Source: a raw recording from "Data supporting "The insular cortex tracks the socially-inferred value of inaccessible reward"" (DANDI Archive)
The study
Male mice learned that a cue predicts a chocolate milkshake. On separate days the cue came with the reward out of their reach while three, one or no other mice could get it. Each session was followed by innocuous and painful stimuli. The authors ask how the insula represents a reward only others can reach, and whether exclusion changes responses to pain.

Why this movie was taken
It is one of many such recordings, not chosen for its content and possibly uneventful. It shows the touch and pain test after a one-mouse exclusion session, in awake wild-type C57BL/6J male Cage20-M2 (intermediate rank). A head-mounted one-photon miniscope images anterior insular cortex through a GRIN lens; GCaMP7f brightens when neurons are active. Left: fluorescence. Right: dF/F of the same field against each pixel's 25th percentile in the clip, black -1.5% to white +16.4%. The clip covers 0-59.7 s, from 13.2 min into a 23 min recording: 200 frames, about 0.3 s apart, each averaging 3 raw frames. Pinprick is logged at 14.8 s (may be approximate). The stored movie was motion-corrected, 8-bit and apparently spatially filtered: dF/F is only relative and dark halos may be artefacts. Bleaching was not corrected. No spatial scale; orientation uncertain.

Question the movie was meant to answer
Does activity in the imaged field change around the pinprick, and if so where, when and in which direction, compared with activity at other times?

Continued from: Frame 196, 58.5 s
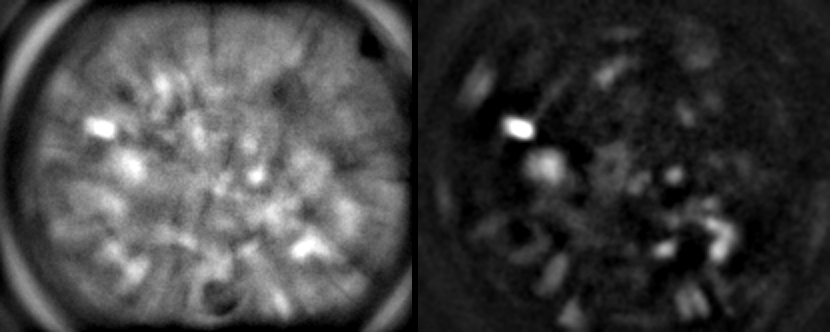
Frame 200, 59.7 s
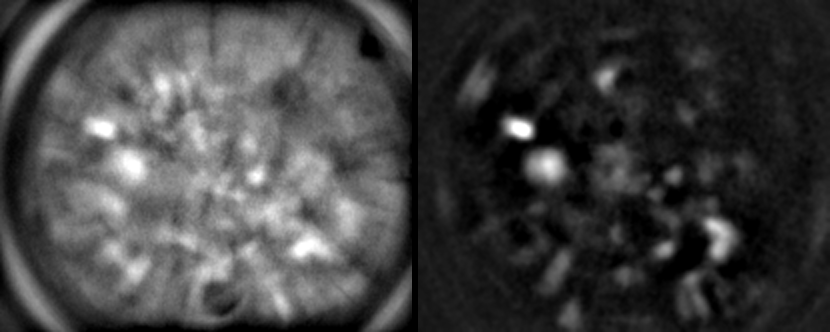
Insular activity ends the clip still divided among a few sustained neurons, 44-45 s after the logged pinprick. The strongly firing cell stays near the display ceiling while its neighbour keeps brightening into a rounder source, also in raw fluorescence, so this neighbour probably increases its firing. The straight line nearly disappears by 59.7 s although the soma stays bright. That further weakens my dendrite reading, but cannot exclude faster dendritic clearance or a focus change. The crescent group holds, one compact central neuron dims, and a few faint small sources emerge from about 59.1 s.

Across the minute, activity did rise around the needle. The share of the view above 4% dF/F, about 1.5% for most of the first 12 s, grew to 3.8% by 18-22 s, with more cells rising than falling. But this growth began about 2 s before the log, the cells joined at staggered times, and rises as large or larger came near 36, 45-47 and 52-55 s. This single trial therefore shows no clear pinprick-locked response. A small or cell-specific response, or one preceding a late log, could still be hidden in this turnover, and testing that would need repeated, precisely timed stimuli.

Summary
Anterior insular neurons, known from other work to combine bodily, pain, motivational and social signals, fired here in a changing, sparse pattern. GCaMP7f reports their spiking with a lag, and one-photon blur mixes cells, neuropil and focus changes. At 0 s two neurons dominated. A second group rose together by 4.2 s, and from 9.6 s a small cluster took over. Recruitment of further cells began at about 12.5 s, before the logged pinprick at 14.8 s, and continued at staggered times to about 20 s. Several cells peaked together near 25 s, one angular soma stayed dominant to 28.5 s, and activity then fell back to its starting level by 31-33 s. A loosely coordinated event near 36 s broke up by 41 s. Activity grew again from about 44 s, with strong sources near 47, 51.6 and 56 s. At 59.7 s two neighbouring sources and a crescent-shaped group remained active. Most transients lasted seconds, suggesting sustained firing rather than single bursts, and several positions lit up more than once, suggesting that the same neurons return in the turnover. Sideways movement was a few percent of a soma's width and too small to explain the transients.

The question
The movie answers partly. Activity does change around the pinprick, and the net direction is up: the share of the view above 4% dF/F rises from about 1.5% in most of the first 12 s to 2.6% at 14.4 s and 3.8% at 18-22 s. Sources brighten within and around the active cluster, on the far side and near the lens edge, while a smaller number dim. No earlier rise is as large; the group event at 4.2 s reached about 2.3% and lasted 1-2 s. But the growth starts about 2 s before the log, the onsets are staggered over more than 5 s, and similar or larger steps occur near 36, 45-47 and 52-55 s, the last reaching almost 8%. In a pinprick clip from another mouse, a similar measure showed no clear step at the needle. I therefore see no clear pinprick-locked population response. One trial, an approximate log and relative dF/F cannot exclude a small or cell-specific response, or establish inhibition.

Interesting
1. Nearby neurons follow opposite time courses: the angular soma faded as its small companion rose (31-36 s), then recovered slightly as the companion fell (41.1 s). They could have separate inputs or inhibit each other. I am fairly sure they differ, unsure why. Source extraction across the session, then two-photon imaging with single-cell stimulation, would test this.

2. Loosely coordinated rises recur, near 4, 25, 36 and 52-54 s, perhaps reflecting arousal, movement of the animal or handling. Confidence that they are neural is moderate: lateral displacement is excluded as the main cause, a focus change is not. Synchronised video, pupil and accelerometer recordings, with a calcium-independent reference channel, would separate behaviour from focus.

3. Thin processes fade while the adjoining soma stays bright (24-28.5 and 56.4-59.7 s). Dendritic calcium may clear faster than somatic calcium, but the second line runs parallel to other lens-stretched sources near it, and a vessel edge or separate cell could mimic the first. Confidence is low, lowest for the second. Sparse labelling with two-photon imaging of soma and dendrite would test it.

